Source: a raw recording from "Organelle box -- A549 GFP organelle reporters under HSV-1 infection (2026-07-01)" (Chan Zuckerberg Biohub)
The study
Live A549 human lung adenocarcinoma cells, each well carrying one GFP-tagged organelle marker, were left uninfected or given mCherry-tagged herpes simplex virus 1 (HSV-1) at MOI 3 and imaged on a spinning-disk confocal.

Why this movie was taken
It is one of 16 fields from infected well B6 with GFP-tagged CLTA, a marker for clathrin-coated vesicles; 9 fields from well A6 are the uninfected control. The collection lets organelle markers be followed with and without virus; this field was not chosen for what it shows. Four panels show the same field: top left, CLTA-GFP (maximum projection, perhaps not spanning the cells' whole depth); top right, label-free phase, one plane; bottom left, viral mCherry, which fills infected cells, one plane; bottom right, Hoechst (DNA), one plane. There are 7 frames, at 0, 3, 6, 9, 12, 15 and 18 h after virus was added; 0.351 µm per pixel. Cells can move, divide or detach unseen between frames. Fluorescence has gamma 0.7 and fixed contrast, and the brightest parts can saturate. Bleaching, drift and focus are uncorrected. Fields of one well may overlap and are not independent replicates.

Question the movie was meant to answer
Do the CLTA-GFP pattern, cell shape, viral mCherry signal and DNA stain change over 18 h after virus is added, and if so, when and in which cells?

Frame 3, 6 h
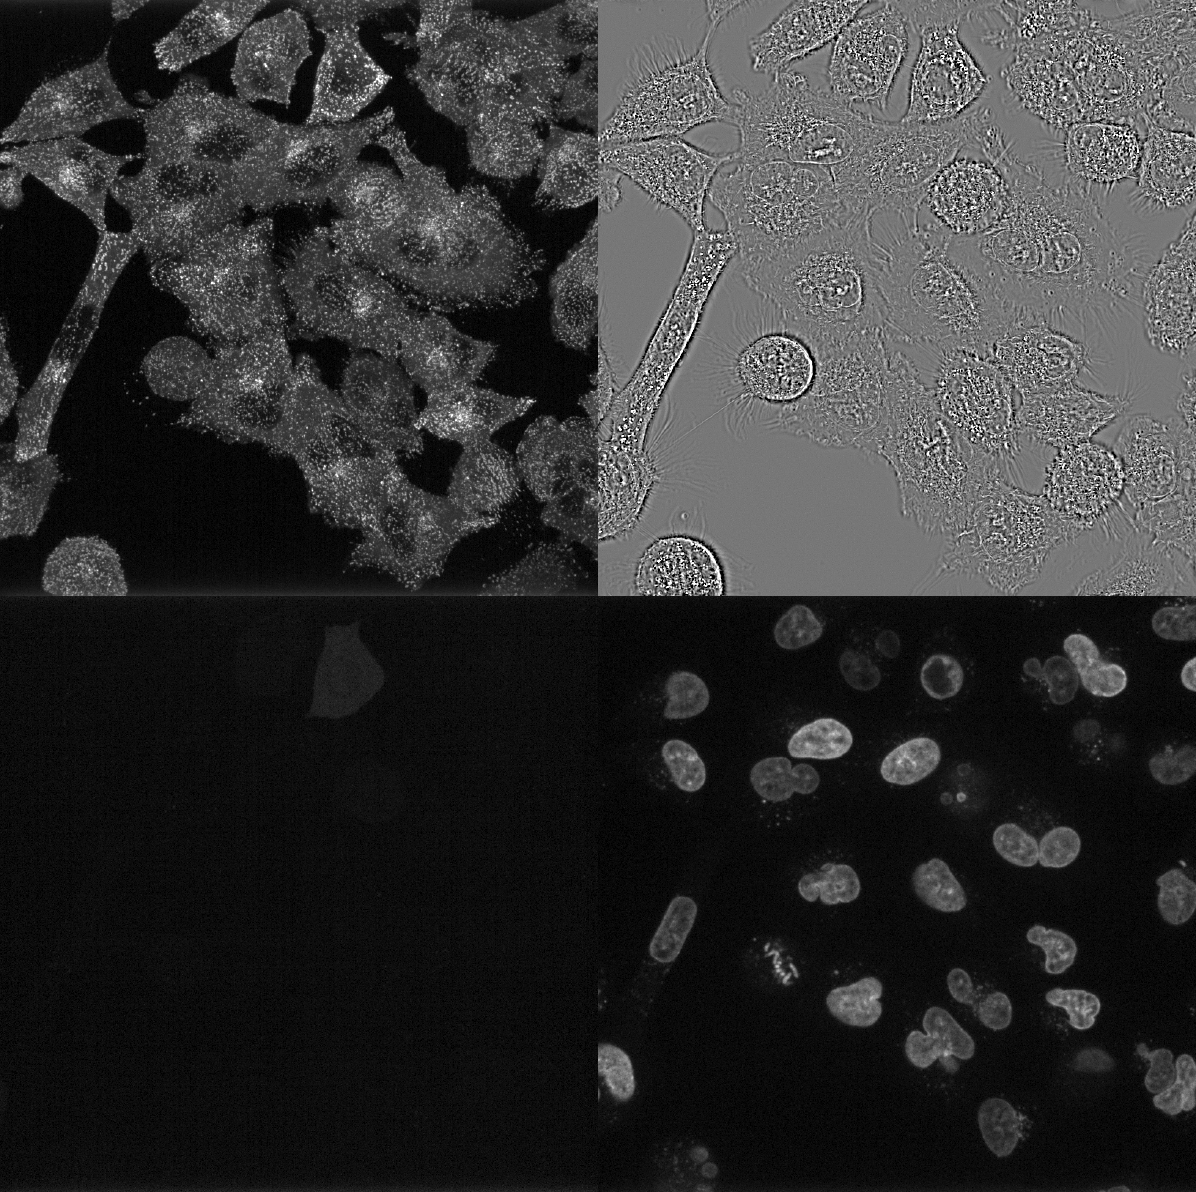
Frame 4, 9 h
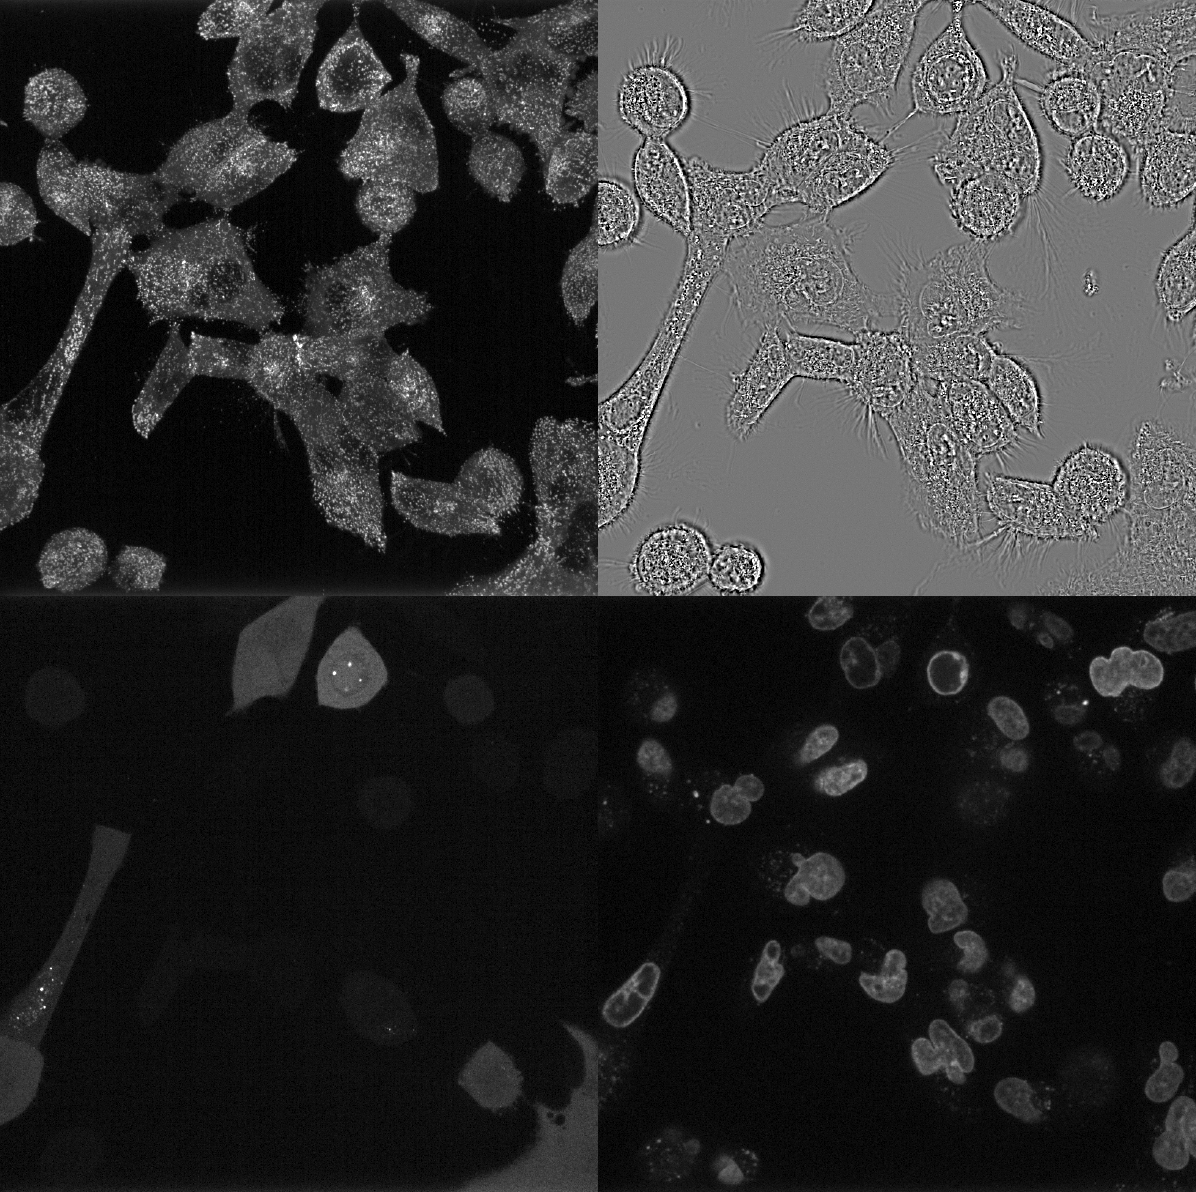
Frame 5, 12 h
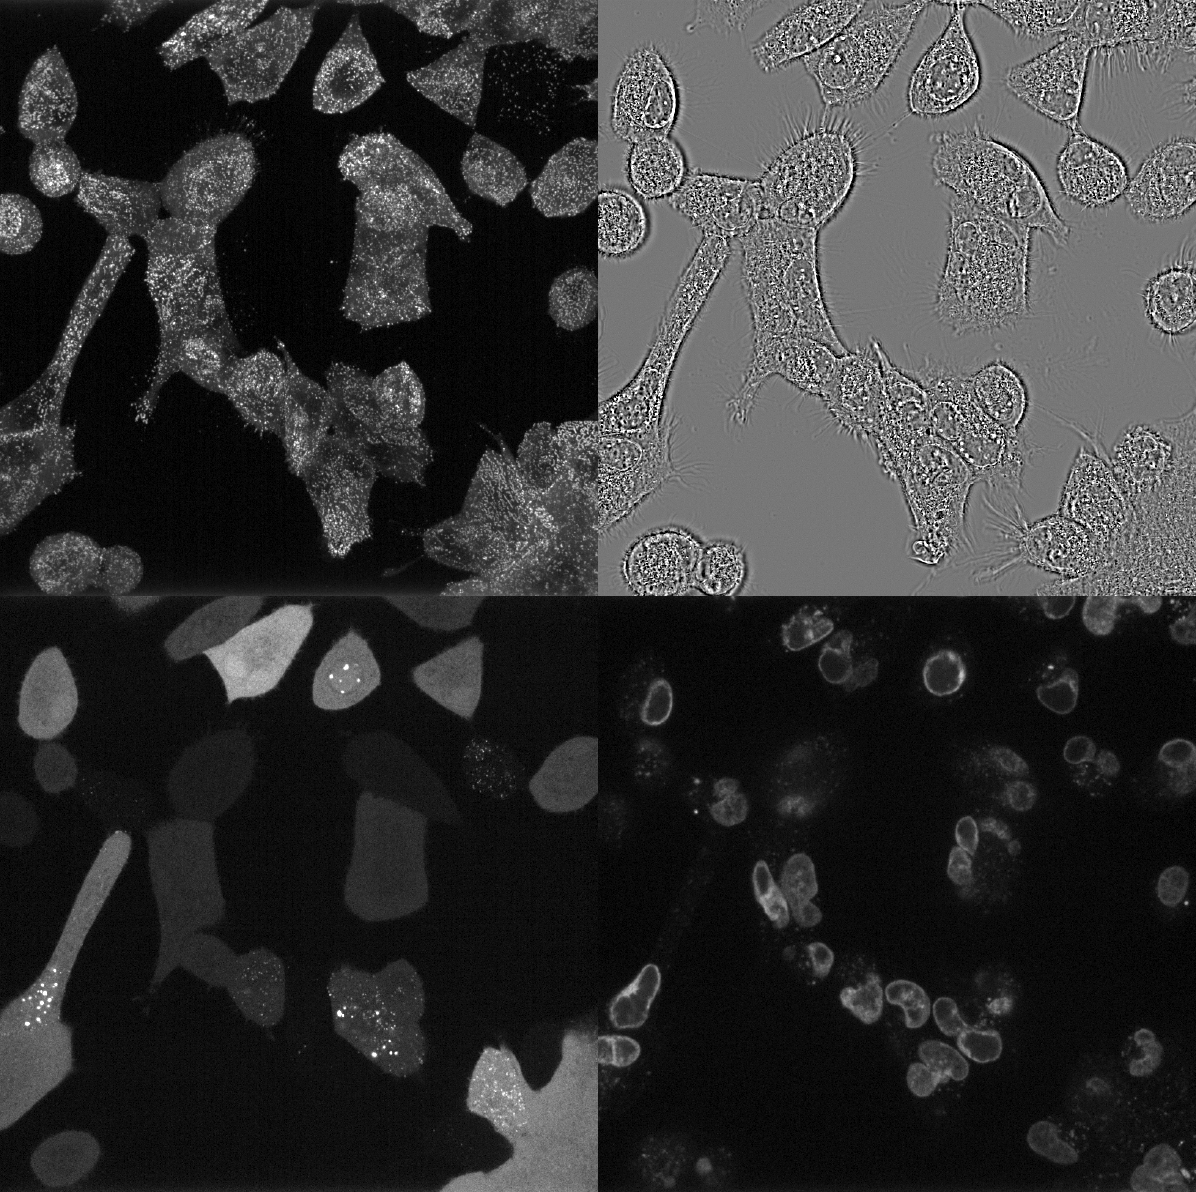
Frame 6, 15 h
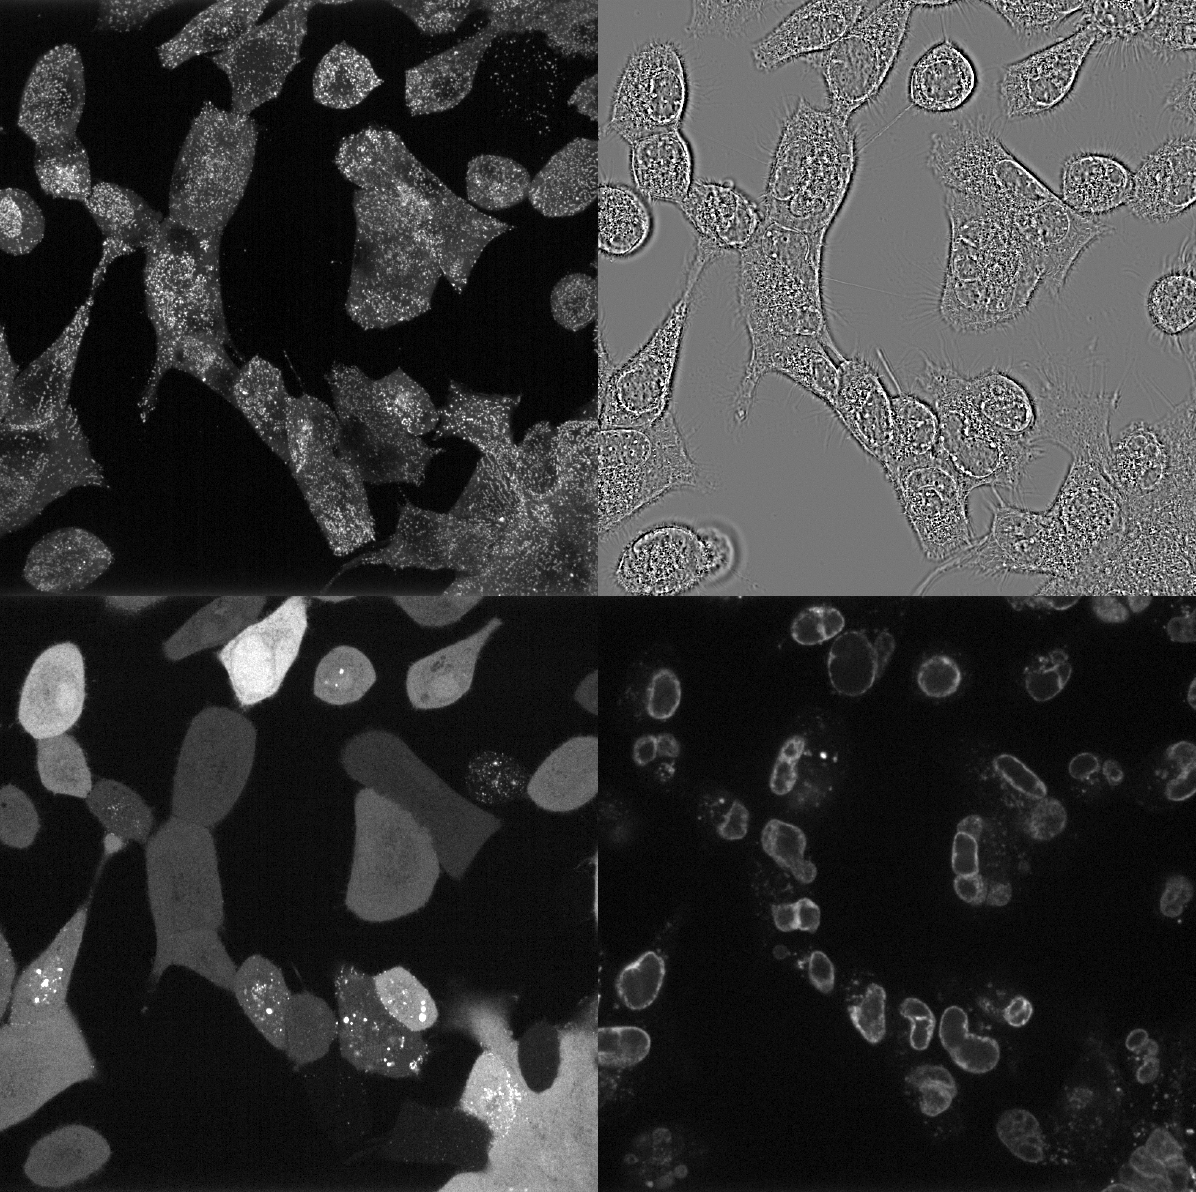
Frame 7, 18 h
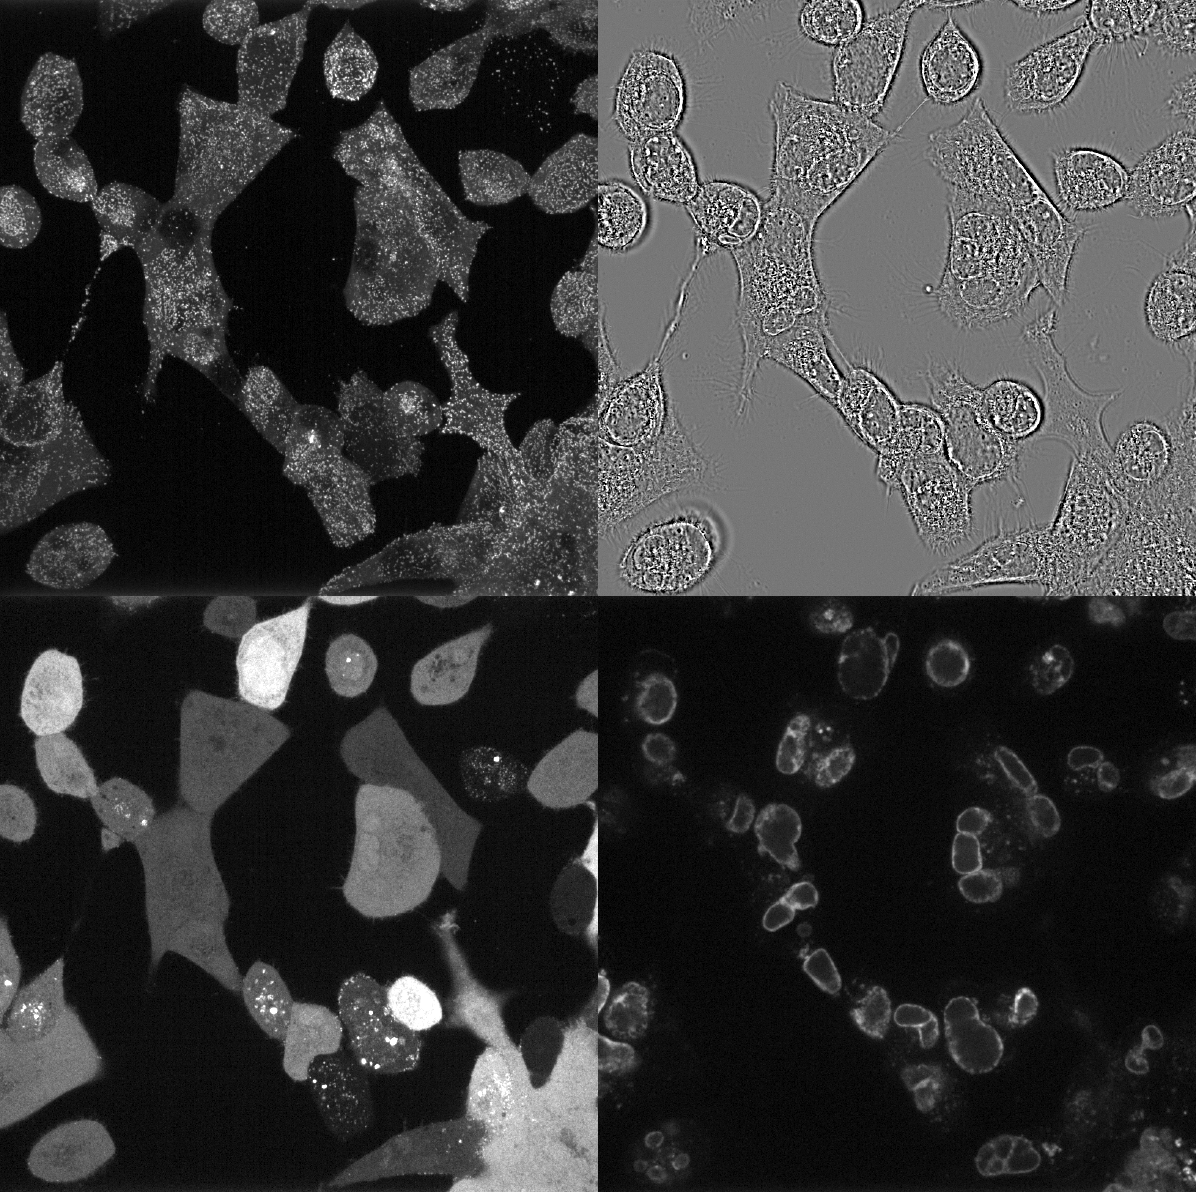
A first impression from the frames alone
Nuclear-region mCherry foci become fewer in the first infected cell, while the spindly cell's foci enlarge. Frames: the first positive cell shows several small mCherry foci at or over the nucleus at 9–12 h, about two at 15 h and one or two at 18 h. Its mean signal has roughly plateaued by 15 h. In the spindly cell the foci instead enlarge by 12 h and stay numerous. Inference: the foci may fuse or be consumed, as liquid-like or assembly bodies could, and the stage may differ between cells. Replication compartments are known to coalesce, but it is unknown whether these foci belong to them. One optical plane and a cell that rounds up could also hide foci.

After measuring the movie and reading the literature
Red spots fade in an infected nucleus; cause untested
In one herpes-infected cell the bright red spots inside the nucleus, seen in a single optical slice, number four, five, three and two from 9 to 18 hours; merging does not fit, but the data cannot tell spots that left the slice from spots that truly vanished.

The test this finding needs, an mCherry z-stack, cannot be run: mCherry was recorded in one slice. What follows is about the slice.

The first cell to show viral mCherry carries compact red foci inside the ring of marginalised chromatin. At 9, 12, 15 and 18 h there are 4, 5, 3 and 2 above 6 SD, so a rise precedes the fall. A fixed-contrast count gives 4, 6, 6, 12, which I read as late noise. Diffuse nuclear mCherry is flat from 12 h, so bleaching is unlikely. Bright foci pasted in at full strength are recovered; half-strength ones often are not. The spindly cell's foci do enlarge by 12 h, but its focus signal also halves afterwards, so the two cells are less opposite than proposed.

Fusion fits poorly. All four foci of 9 h are still separate at 12 h, in an arrangement that 3 of 400 random layouts match. The two then lost lay far from survivors, and survivors did not gain signal. After 12 h the matching is weak (24 of 400) and then at chance (329 of 400), so late identities are unknown.

Two explanations remain. In the first, which I put at about 50%, the slice moved relative to the nucleus as the cell rounded: its footprint shrank from 505 to 298 um2, the Hoechst ring broadened and lost contrast, and one focus came into focus between 9 and 12 h. But the ring change is at most a pixel and comparison nuclei vary over the same range. In the second, about 30%, foci are really lost late in infection. Focus signal fell to half or less of its peak in 3 of 9 scored cells, and those three had the most mCherry at 9 h. This goes against a pure slice effect, though cells were chosen by eye, the test came after the data, and one decliner had only one or two dim foci. Of five further early cells, one gained signal and four had too few foci to judge.

Single-slice recording could produce the decline; gamma and saturation distort the intensity sums. The fields come from one well and are not independent. Uninfected field A6_2 has no mCherry cells.

The nearest paper opened, PMC3432071, describes nuclear aggregates of tagged capsid protein VP26; PMC8123221 shows fusion of ICP4-labelled compartments in 3D. The tagged protein here is unnamed, so I assign the foci to neither. I label it an artefact of sampling as the likeliest single account, not a proven one.

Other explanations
Real dissolution, export or consumption at a late stage, about 30%. For: in-plane sum halves while diffuse mCherry is flat; the 3 of 9 decliners are the 3 most advanced at 9 h. Against: one decliner is nearly empty (1-2 dim foci); of five further early cells B6_3 (226,25) gains signal (0, 12, 48, 56, though its crop grows and includes neighbours), and the other four have only 0-2 detected foci, so they neither support nor refute it; B6_13 (187,436) looks by eye to gain small spots that the detector misses.
Fusion/coalescence, about 7%. For: the top focus is larger at 12 h (22 px against 9). Against: all 4 foci of 9 h are still separate at 12 h; the two gone by 15 h were far from survivors; the top focus falls 15.9 to 11.0 and the total falls. Contacts between 3 h frames or out of plane are not excluded.
Detection limit from brighter background and saturation, about 8%. Full-strength bright foci are recovered, dimmed ones often not.
Bleaching or display artefact, about 5%. Diffuse nuclear mCherry stays flat.

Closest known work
Nearest: PMC3432071 (passages opened): tagged VP26 forms nuclear aggregates in HSV-1 infection depending on tag, cell type and progression. Same: bright nuclear foci within hours. Different: tag here unknown; fixed populations to 12 h, not one cell followed; the passages read report no loss of aggregates.
PMC4664988 (passages opened): review calling 'assemblons' dead-end capsid-protein aggregates. Same appearance; identity here not established.
PMC8123221 (passages opened): ICP4-labelled replication compartments move, fuse and grow in 3D stacks every 10 min. Different: named marker, early times; our foci lose in-plane signal.
What would be left as new: loss of such foci in a live cell, which is not shown here.

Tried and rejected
Fixed-contrast counts in the first cell at 15-18 h (6, 12) were treated as noise. Spot SNRs and perinuclear hits in a check were invalid (detector overwrote its input) and redone; a check's 60-layout test was replaced by 400 layouts in a check. My first draft said a decline is 'not a general stage' because most cells gain signal; withdrawn, since most cells that gain were infected later. The ring-broadening control did not show specificity. B6_13 (400,350) could not be scored (texture, saturation). Counts in multinucleate cells mix nuclear and cytoplasmic spots. A check's spots in some B6_3 and B6_13 masks may sit at seams between cells and were not used as focus counts.

